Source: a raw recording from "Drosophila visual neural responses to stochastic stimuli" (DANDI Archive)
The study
The authors alter ion channel expression in single neuron types of the Drosophila motion-detection circuit and ask how the timing of excitatory and inhibitory inputs bears on the speed tuning of motion detection. T4 cells, selective for moving light edges, receive excitation from Mi1 and Tm3 and inhibition from Mi4 and the amacrine cell CT1.

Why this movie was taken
It is one of many recordings collected to measure visual responses of circuit neurons with and without channel manipulation. This is a control female (Mi1_ArcLD, no manipulation listed); other flies express the sodium channel NaChBac in Mi1. Mi1 neurons in the optic lobe of a living fly are imaged by two-photon microscopy (930 nm) with the voltage indicator ArcLight, which dims slightly on depolarisation. One grey fluorescence panel. The session used visual stimuli, but what was shown during this clip, and when, is not stored. The clip covers 0 to 59.69 s in 195 frames, each averaging 4 raw frames (stated rate 13 Hz; a conflicting 3 Hz header is taken as an error). Averaging and 1 px smoothing limit fast or small signals. Frames appear motion-corrected, so black margins and jumps may occur; 4 badly shifted raw frames were moved back. Stripes or uniform flicker are probably stray stimulus light. Contrast is fixed; bleaching is uncorrected; scale and orientation are not recorded. The excerpt was not chosen for its content and may be uneventful.

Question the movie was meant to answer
Does the ArcLight fluorescence of Mi1 neurons change over time in a control fly during a visual-stimulus session, and if so, where and how?

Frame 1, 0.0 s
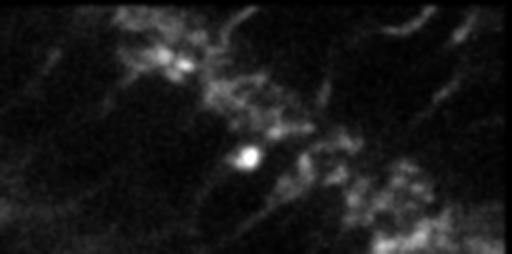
The Mi1 neurons form an ON-pathway relay through the medulla, with roughly one cell per column and so one per point in visual space. In earlier work, each Mi1 receives input mainly from L1, whose glutamate release falls when light comes on; glutamatergic and GABAergic inhibition together make the response ON-selective (PMC6845231). Mi1 then depolarises in a graded way and excites T4 dendrites in the deepest medulla layer with acetylcholine. How quickly this voltage rises and decays helps set which speeds T4 prefers. This control fly shows Mi1 without NaChBac, so ArcLight should report its native dynamics as small dimmings on depolarisation.

Here, the labelled neurites branch into a patchy, oblique band where arbors of neighbouring columns abut. Mi1 arborises in layers M1, M5 and M9/10 (PMC5991427); thin processes leave this band on both sides, so it is probably M5, with axon segments cut by the optical plane. Medulla cell bodies lie in the cortex around the layered neuropil (PMC5991427), so the very bright compact body beside the band is more likely a neurite swelling or accumulated indicator than a soma; its clipped core would hide small dimming. ArcLight brightness varies between arbors, but that reflects expression, membrane density and focus as much as voltage. One frame therefore gives intact anatomy and a starting level, and cannot say whether any Mi1 is at rest or responding.

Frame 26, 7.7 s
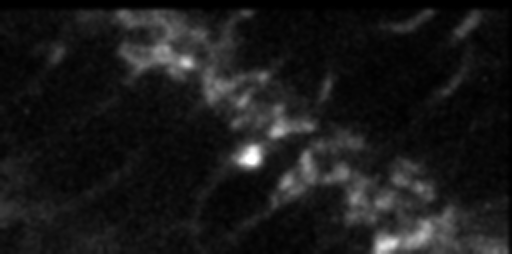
The Mi1 neurons show no voltage response that can be separated from movement here; the living brain is shifting slightly through the optical plane. The upper arbor's two bright spots soften by about 2.5 to 3.7 s, recover by 5.5 s, then look different again at 7.7 s, when the middle arbors break into sharper clumps. Axon segments outside the band lengthen, shorten or bend along with these changes, and the compact body becomes more lobed. Neurites cannot remodel and revert within seconds, so different depths of the same arbors are probably being sampled. The larger registration margins at 2.5, 3.7 and 7.7 s fit this.

One change is less like refocusing. Between 5.5 and 6.2 s all arbors, the axon segments, the compact body and the surrounding haze dim together by about a fifth with their outlines kept, then recover by about 7.4 s. Depolarisation dims ArcLight in this way, but a fifth is large for a graded Mi1 response, and the tissue is shifting quickly at this moment. Less light reaching or leaving the tissue as it moves is likelier, though a field-wide voltage contribution cannot be excluded. Muscle contractions or haemolymph pumping could be moving the brain, and small graded responses could be hidden by this motion and the frame averaging.

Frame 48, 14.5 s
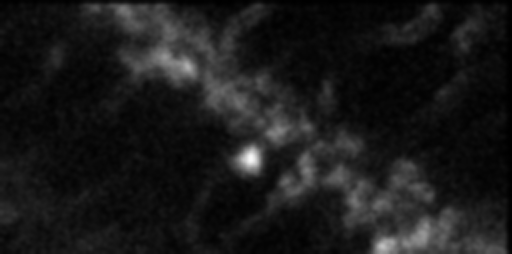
The Mi1 arbors still give no separable voltage response; the brain is moving again, in two brief episodes. Arbors, axon segments and the compact body keep much the same form until 11.1 s, blur together at 12.3 s, sharpen at 13.2 s, then blur more strongly at 14.5 s. The upper arbor's bright spots and the compact body lose peak brightness as they spread, so their light is probably being smeared or defocused. Depolarisation would dim ArcLight without widening a neurite, and a local visual response would not blur every process at once.

By 13.2 s the registration margins have also changed, so the tissue has shifted position. Bouts of muscle activity are a plausible cause, though none is visible. My earlier depth explanation was too narrow: movement within each averaged frame could also cause the softening. The same branches return at 13.2 s, indicating intact arbors, while their voltage remains unresolved.

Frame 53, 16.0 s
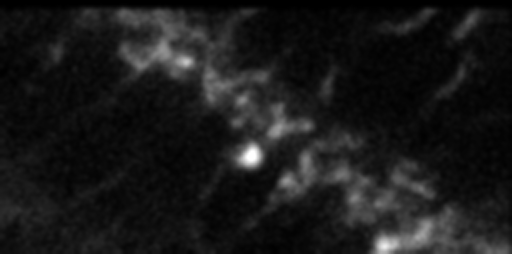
The brain settles after the jolt, and the Mi1 neurons emerge with the same arbors and still no separable voltage response. The arbors, the axon segments and the compact body all sharpen together between 14.5 and 14.8 s, within about one averaged frame. Such an abrupt, shared recovery favours movement smearing the 14.5 s frame, probably a brief twitch, over any change in membrane potential.

A slower shift follows. By 15.7 to 16.0 s the curved process beside the upper arbor has faded and the thin process below the compact body has become fainter and shorter, while the axon segments on the far side of the band stay distinct. The middle arbors separate into clearer clumps and the registration margin widens. The tissue is therefore probably relaxing or drifting through the optical plane, which would dim some neurites and not others. That patchy fading could mimic local depolarisation. In earlier work, Mi1 responses to light rise and fall within a few hundred milliseconds, so this averaging would blunt them.

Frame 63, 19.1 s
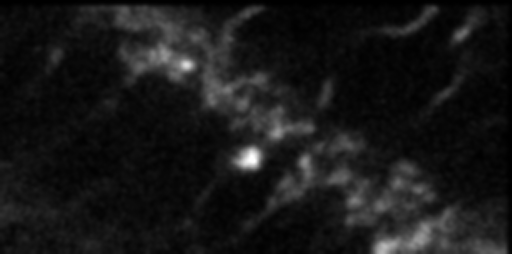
The brain keeps rocking through the optical plane, and the Mi1 neurons still show no voltage response that stands apart from it. The curved process beside the upper arbor, faint at 16.0 s, is clearer at 16.9 s, weaker again around 18.2 to 18.5 s, and at 19.1 s can be followed down to the band. A neurite cannot grow and retract that fast, so this is probably the same process entering and leaving focus. My reading of the earlier fading as relaxation or drift was too one-directional: the tissue moves back and forth. Haemolymph pumping or weak muscle activity could drive this, but neither is visible.

At 19.1 s the middle clumps are dimmer and less distinct, while the upper arbor's bright spot is sharper. Local depolarisation could dim some columns, but the clumps also change shape and a nearby neurite brightens, which fits a new depth better. Any graded Mi1 signal remains unresolved.

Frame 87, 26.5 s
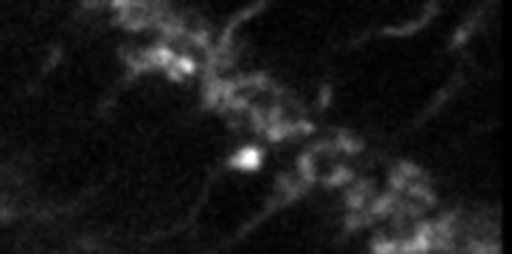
The brain still rocks through the optical plane, and a brief jolt and a brief dimming now interrupt it; neither is readable as a Mi1 response. At 20.6 s the arbors, axon segments and compact body blur together, losing about a third of their fine detail, and all are sharp again by 21.2 s, which suggests a twitch. The rocking has a recognisable pattern. Around 22.8 to 24.0 s the far axon segments are crisp while the curved process beside the upper arbor fades. By 25.2 to 26.5 s that process returns, the far segment nearest the band becomes fainter, and the registration margin moves to another side. Sideways displacement and depth therefore change together.

At 25.5 to 25.8 s the arbors, the compact body and the haze dim together, by about 13% relative to 25.2 s, with outlines largely kept, and recover by 26.2 s. Depolarisation could dim ArcLight like this, but so large a drop, shared by the haze and the compact body, is more likely less light reaching or leaving the moving tissue; a field-wide voltage contribution cannot be excluded.

At 26.5 s the upper arbor regains a second bright spot. Hyperpolarisation would brighten ArcLight, but the arbor's outline changes too, so a new depth is likelier. The thin process now traces from the compact body into a long curve, making a swelling on a neurite likelier than loose indicator, although a fibre passing underneath remains possible.

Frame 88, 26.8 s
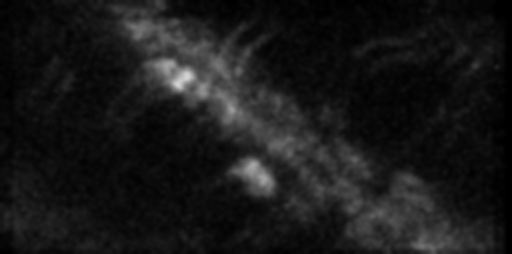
The brain jolts within this single averaged frame, and the Mi1 neurons appear in at least two positions at once. The curved process beside the upper arbor becomes two parallel strands, the far axon segments and the short segment on the opposite side double too, and the compact body stretches into two lobes. All separate in much the same direction, roughly along the band, so one rigid displacement explains them; neurites could not duplicate in 0.3 s.

Paired copies rather than an even smear suggest a quick jump between two resting places, faster than the earlier rocking. A muscle twitch is plausible, but raw frames aligned differently by motion correction could look the same. This strengthens the within-frame movement reading of 14.5 s.

The compact body and fine processes dim because their light is split between positions, perhaps with some defocus. Depolarisation would dim ArcLight without doubling an axon, so this frame gives no usable Mi1 voltage reading.

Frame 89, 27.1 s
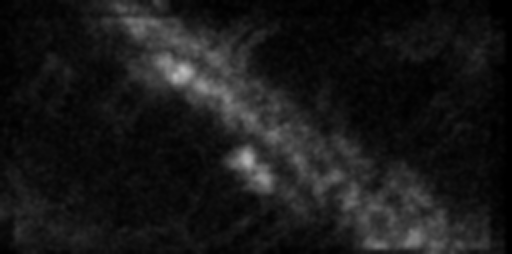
The brain is still displaced or moving, so the disturbance that began by 26.8 s spans a second averaged frame, and the Mi1 neurons again give no usable voltage reading. The compact body now separates into two spots with a dim gap, again roughly along the band. The far axon segments almost vanish and the paired strands beside the upper arbor become faint. A swelling or soma could not divide in 0.3 s, so the spots are probably mostly copies of one structure, though its earlier lobes may contribute.

Registration edges now cut across the band's upper end and lower arbors, so differently shifted raw frames are being averaged. That makes alignment error at least as likely as real tissue displacement, and my "quick jump between two resting places" was too specific. A longer muscle contraction could start such an episode, but none is visible. Fine axons lose contrast most when their light is spread or leaves focus, so their fading is not evidence of depolarisation.

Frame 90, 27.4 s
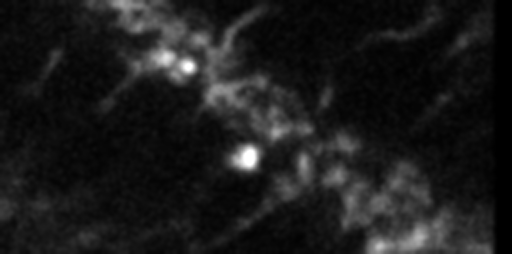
The Mi1 neurons come back single as the disturbance ends, within about one averaged frame, but the brain has come to rest at a different depth. The compact body is one again with only a small side lobe, and the process beside the upper arbor is one strand. This supports displaced copies for the doubling at 26.8 to 27.1 s; the small lobe probably belongs to the body itself. A brief twitch or misaligned raw frames would both end this abruptly, but the altered depth that remains shows that the tissue itself moved.

Compared with 26.5 s, just before the jolt, the upper arbor's broader spot stands out about half again as strongly and the curved process about a third more, while the outer far axon segments are about 30% fainter. Hyperpolarisation would brighten ArcLight, but would not brighten some neurites while fading others, so the upper arbor has probably moved into focus as the far segments left it. The arbors, the compact body and the haze also brighten together by roughly a tenth, which a change in light reaching or leaving the tissue would explain more simply than voltage.

The fine fibre beneath the compact body has left focus, while the separate long process below the band runs clearly into the arbors.

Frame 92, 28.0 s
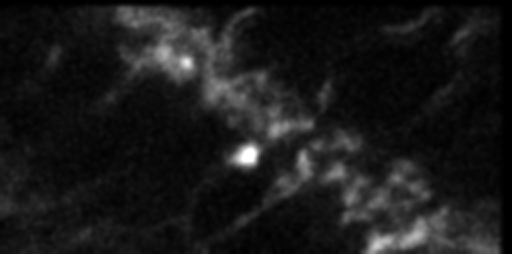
The brain is moving again after the jolt, and the Mi1 neurons shift in depth once more, with no separable voltage response. All arbors and axons soften slightly at 27.7 s. By 28.0 s the lower arbors and the long process below the band are crisp, while the upper arbor's bright spots have dimmed and the far axon segment nearest the band has shortened. Opposite changes along one layer suggest that the tissue has shifted or tilted in depth, and a new registration margin supports displacement.

Depolarisation of a few columns could dim the upper arbor alone. However, its smaller third spot also dissolves into haze, and graded ArcLight responses would probably be only a few percent, so refocusing fits better.

The very fine fibre below the compact body is visible again, descending from it and separate from the long process. Its return with the change of depth keeps a swelling on a neurite plausible.

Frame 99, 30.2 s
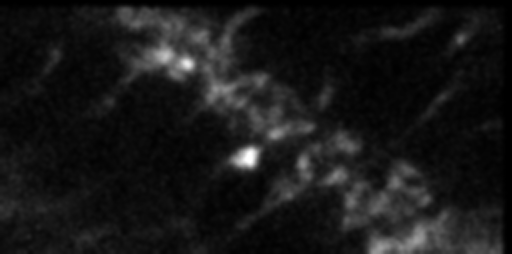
The brain makes another brief excursion and settles, and the Mi1 neurons keep the same arbors without a separable voltage response. From 28.3 to 28.9 s the upper arbor's third spot reappears and the far axon segment nearest the band lengthens. The upper arbor, axons and middle arbors then soften together, most strongly at 29.8 s, and sharpen again by 30.2 s. Depolarisation followed by repolarisation could dim and restore ArcLight this quickly, but it would not blur axon outlines, so movement or defocus is likelier.

The return is incomplete: at 30.2 s the long process below the band is shorter, the fine fibre beneath the compact body is lost and that body is more wedge-shaped, which suggests a slightly different depth. At 28.6 to 28.9 s the upper arbor and long process were both clear, so my 28.0 s picture of opposite focus along the band was too simple. The fine fibre's link to the compact body remains unsettled.

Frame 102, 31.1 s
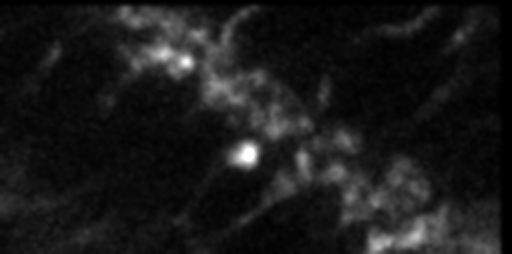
The brain slides gradually to another depth over about 0.9 s, and the Mi1 neurons show no separable voltage response. At 30.5 s the arbors are nearly unchanged. By 30.8 s the middle arbors lose their fine strands, and by 31.1 s the far axon segment nearest the band has become faint and broad, as has the process descending from the upper arbor. Meanwhile the long process below the band sharpens and the compact body rounds up. Depolarisation could dim the middle columns, but would not widen an axon while sharpening another neurite, so refocusing is likelier.

The fine fibre below the compact body returns at 31.1 s, aligned with it, in a view resembling 28.0 s. This reappearance makes a swelling on that neurite more plausible, though contact is still not resolved.

The upper arbor's bright spots persist this time, so their dimming at 28.0 s needs more than this depth alone: probably a different tilt, though a small voltage contribution cannot be excluded.

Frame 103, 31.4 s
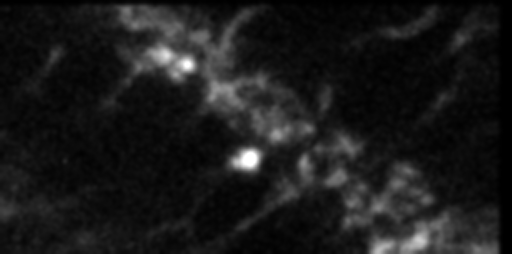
The brain shifts again within about 0.3 s, and the Mi1 neurons come back into finer focus with no separable voltage response. The middle arbors regain fine strands looping around dark gaps, probably filled by unlabelled partner neurites. The process descending from the upper arbor is thin and traceable again, and the far axon segment nearest the band narrows. Hyperpolarisation would brighten ArcLight but would not sharpen these outlines, so the softening at 31.1 s was probably partly movement blur, not only the depth change I described.

The compact body and lower arbors move farther in the same direction than the upper arbor does. Slight rotation or stretching of the tissue could cause this, as could movement during line-by-line scanning.

The compact body's side lobe separates more clearly, supporting a real part of it. The fine fibre beneath now fades before reaching the body, while its lower part meets another faint process, so their connection remains unsettled.

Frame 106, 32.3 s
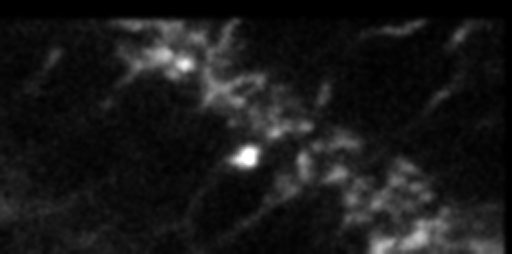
The brain moves after a brief softening to a depth closer to the one it held before the jolt, and the Mi1 neurons still show no separable voltage response. At 31.7 s the far axon segments and the long process below the band blur together, then recover by 32.0 s, which fits another short movement. By 32.3 s the registration margin has widened. The arbor next to the upper one has resolved into a branching point whose fine neurites enclose a dark gap, and the far axon segments are crisp. Meanwhile the upper arbor's broader spot stands out about a third less and the long process dims. Local depolarisation could dim the upper arbor, but neighbouring branches change form over the same interval and the far segments brighten, so refocusing is likelier and any voltage contribution stays hidden.

The compact body's side lobe now merges into a taper, and the fine fibre curves up toward that side. The lobe I treated as a separate part may therefore be the start of a neurite, which favours a swelling, although a gap too faint to resolve could remain.

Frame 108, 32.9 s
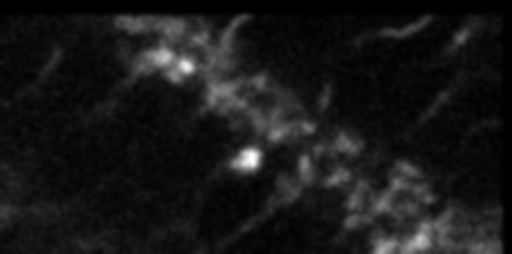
The brain slides back through the optical plane over about 0.6 s, and the Mi1 neurons show no separable voltage response. The branching point beside the upper arbor loses its crisp arms in two steps, blurring at 32.6 s and becoming a dim patch around a wider dark gap by 32.9 s. Meanwhile the curved process above it becomes a smooth strand, the short axon segment on the opposite side lengthens and the long process below the band sharpens. Depolarisation could dim the middle columns, but would not bring other neurites into view, so refocusing is likelier. The narrower registration margin also supports displacement.

The upper arbor's bright spots stay distinct, so dimming is not uniform along the layer; a small local voltage contribution remains possible.

The compact body dims slightly and its taper becomes blunter, while the fine fibre beneath it fades. The neurite link I favoured at 32.3 s therefore gains no support here, although the fibre may simply have left focus.

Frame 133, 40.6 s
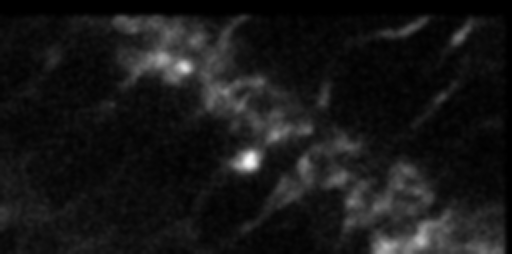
The brain enters a quieter stretch, and the Mi1 neurons stay close to the same positions for nearly 8 s, still without a separable voltage response. No frame is doubled or strongly smeared. The remaining motion is probably mild rocking in depth: the registration margin narrows slightly near 36.6 to 36.9 s and widens again, and by 40.6 s the middle arbors resolve into fine loops and the far axon segments are crisp, while the short axon segment on the opposite side fades to a smudge and the long process below the band shortens.

The upper arbor's broader spot, which stood out after the jolt, loses about 30% of its contrast between 33.8 and 40.6 s, whereas its rounder spot fluctuates. The arbors as a whole do not fade, so bleaching is unlikely. The view meanwhile comes to resemble the one before the jolt more closely, so slow settling back toward the old depth explains the decline best; a sustained local depolarisation could contribute only a little.

The fine fibre beneath the compact body is visible at several moments from 34.2 to 39.4 s, repeatedly curving toward its taper. This restores some support for a neurite-bearing swelling, though contact remains unresolved.

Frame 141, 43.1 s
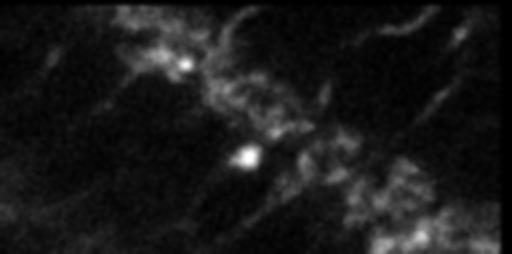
The brain drifts slowly while making small, brief movements, and the Mi1 neurons show no separable voltage response. The registration margin beyond the upper arbor narrows steadily over these 2.5 s, whereas the blurring comes in two short bouts. Far axon segments and middle arbors soften together at 40.9 to 41.5 s, recover by 41.8 s, soften more weakly at 42.8 s and sharpen at 43.1 s. Weak muscle activity on top of slow relaxation could produce both, though neither source is visible.

By 43.1 s the curved process beside the upper arbor is distinct again and the long process below the band extends farther, while its thicker part near the arbors dims. Such opposite changes within one neurite fit a new depth better than depolarisation.

The upper arbor's broader spot stops declining and brightens again from about 41.5 s as the margin narrows. Its recovery adds to the case for refocusing, since bleaching would not reverse. A small voltage contribution remains possible.

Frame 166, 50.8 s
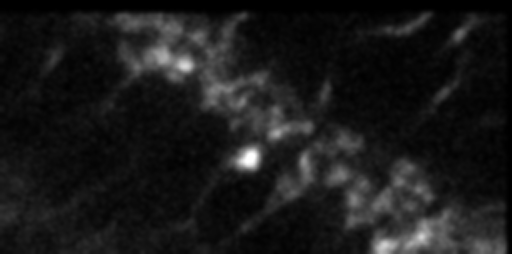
The brain rocks slowly out and back, and the Mi1 neurons again show no voltage response that stands apart from it. The registration margin beyond the upper arbor widens until about 45.5 s and stays wide to 48.0 s, narrows by 49.2 to 49.5 s to roughly where it began, then widens again. The slow relaxation I suggested at 43.1 s was therefore probably one phase of a repeating movement, perhaps driven by slow muscle tension.

Some neurites follow this cycle in opposite senses. The upper arbor's broader spot and the curved process beside it are strong near 43 s, weak around 47 s and strong again at 48.9 to 49.8 s, while the far axon segment nearest the band is clearest from 46.8 to 48.3 s, when they are weak. The rounder spot does not follow. Depolarisation could dim a spot, but would not bring an axon into view in counterphase, so the cycle carries different depths into focus.

At 50.2 s the arbors, axon segments and compact body blur together and sharpen by 50.5 s, another brief jolt.

At 50.8 s the fine fibre can be followed up to the compact body's taper, the best support yet for a swelling on a neurite, although a fibre passing close by remains possible.

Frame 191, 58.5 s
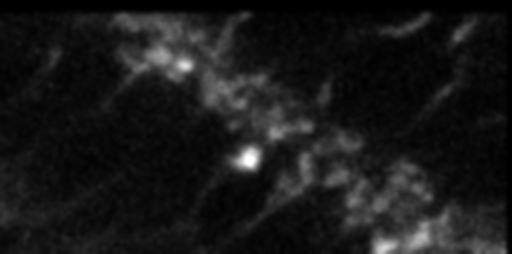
The brain completes another slow swing, and the Mi1 neurons still show no separable voltage response. The registration margin beyond the upper arbor narrows to a minimum at 55.1 to 56.0 s and widens again by 58.5 s. Narrow phases also fell near 6.5, 13.8, 20.3, 26.2, 31.1, 36.9 (weakly), 43.1 and 49.5 s, so the brain has swung about every 6 s throughout, from slow muscle tension, fluid pumping or movement tied to the visual stimulus. The curved process beside the upper arbor and the broader spot strengthen again at 55.4 to 56.0 s and weaken by 58.5 s, as in earlier swings, which fits a depth change.

A softening at 54.8 s interrupts the swing: the rounder spot, middle arbors, far axon segments and compact body all lose contrast, then sharpen by 56.0 s. Depolarisation could dim ArcLight, but would not blur outlines, so movement or defocus is likelier. The rounder spot is also bright at 52.0 s, when the margin is wide, so brief blurring, and possibly small voltage changes, shape it more than the cycle does.

The fine fibre meets the compact body's taper again at 57.2 s and is fainter but still visible at 58.5 s, modestly supporting a neurite-bearing swelling.

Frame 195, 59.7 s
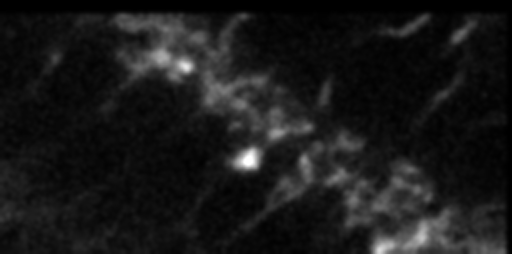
The brain makes one last small movement and the Mi1 neurons end the minute with the same arbors and no separable voltage response. The middle arbors resolve into fine loops at 59.1 s. At 59.4 s the upper arbor's rounder spot dims and broadens while the far axon segments soften, and by 59.7 s all sharpen again. Depolarisation could dim the spot, but would not blur axons too, so movement or defocus is likelier.

The process descending from the upper arbor ends fainter while the short segment opposite it lengthens, suggesting a slightly different depth. The fine fibre still curves faintly toward the compact body at 58.5 to 58.8 s; its upper part fades by 59.7 s and contact remains unproven.

Across this clip, single arbors and axons change mainly with tissue position and focus. The arbors, the compact body and the haze also rise and fall together by about 5%, without net bleaching. Small graded responses, or a field-wide one within those shared swings, may have occurred, but without stimulus times they cannot be separated from movement.

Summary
Mi1 neurons relay brightening through the fly's medulla, roughly one per visual column. In earlier work, light reduces L1's glutamate release, glutamatergic and GABAergic inhibition together shape the ON response (PMC6845231), and Mi1 depolarises in a graded way and excites T4 dendrites with acetylcholine. ArcLight should then dim slightly.

Here, Mi1 arbors of neighbouring columns form a band, probably layer M5, with axon segments and other fine neurites on both sides. This arrangement persists from 0 to 59.7 s, with no visible remodelling. What changes is mainly tissue position and focus. The brain swings through the optical plane about every 6 s. Brief blurs interrupt this at 12.3, 14.2 to 14.5, 20.6, 29.8, 40.9 to 41.5, 50.2, 54.8 and 59.4 s. At 26.8 to 27.1 s neurites appear doubled, from a twitch or misaligned raw frames; they are single by 27.4 s, but at a new depth, with the upper arbor brighter and the far axons fainter. From 32.3 s the view moves back toward the earlier depth without fully matching it. No voltage response could be separated from these movements.

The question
The movie answers this partly. Mi1 ArcLight fluorescence does change, in two ways. Single structures, above all the upper arbor's bright spots and the fine neurites, change with altered outlines or shared blurring, so refocusing explains them better than voltage. In addition, the arbors, the compact body and the haze rise and fall together by about 5%, with drops of roughly 13 to 20% at 6.2 and 25.8 s that keep outlines largely intact. Two other control flies without registration shifts varied by only about 2 to 2.5%, less in common, while another recording of this fly showed similar swings. Movement is therefore the likelier cause, through light reaching or leaving the tissue. Arbor brightness does not decline over the minute, so bleaching is not evident.

Whether Mi1 responded to visual stimuli is not answered. The shared swings or the local dimming of the upper arbor at 28.0 s could include voltage, but stimulus times are missing, and averaging would blunt small responses lasting a few hundred milliseconds.

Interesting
1. The brain moves with a period near 6 s. Registration margins narrowed nine times between 6.5 and 55.4 s, at intervals of 4.9 to 7.4 s, and the curved process came into focus with the same period. Confidence is moderate: the rhythm exceeds what slow random drift would usually give, but one minute is short and the source is unseen. Slow muscle tension, haemolymph pumping or stimulus-linked movement are candidates. Measuring raw-frame shifts against stimulus times while filming the proboscis and abdomen would test it.

2. The compact body may be a swelling on a Mi1 neurite. A fine fibre repeatedly approached its taper (26.5, 50.8, 57.2 s), and a soma is unlikely because medulla cell bodies lie outside the layered neuropil (PMC5991427). Confidence is moderate that fibre and body align and low that they join; accumulated indicator beside a passing fibre remains possible. A z-stack with sparse Mi1 labelling would decide.

3. The middle arbors form loops around dark gaps (31.4, 59.1 s), probably where unlabelled partner neurites run. Confidence is moderate that the gaps are real, because they recur, but low about their contents. Two-colour labelling of L1, Tm3 or T4, or comparison with electron-microscopy reconstructions, could identify what fills them.

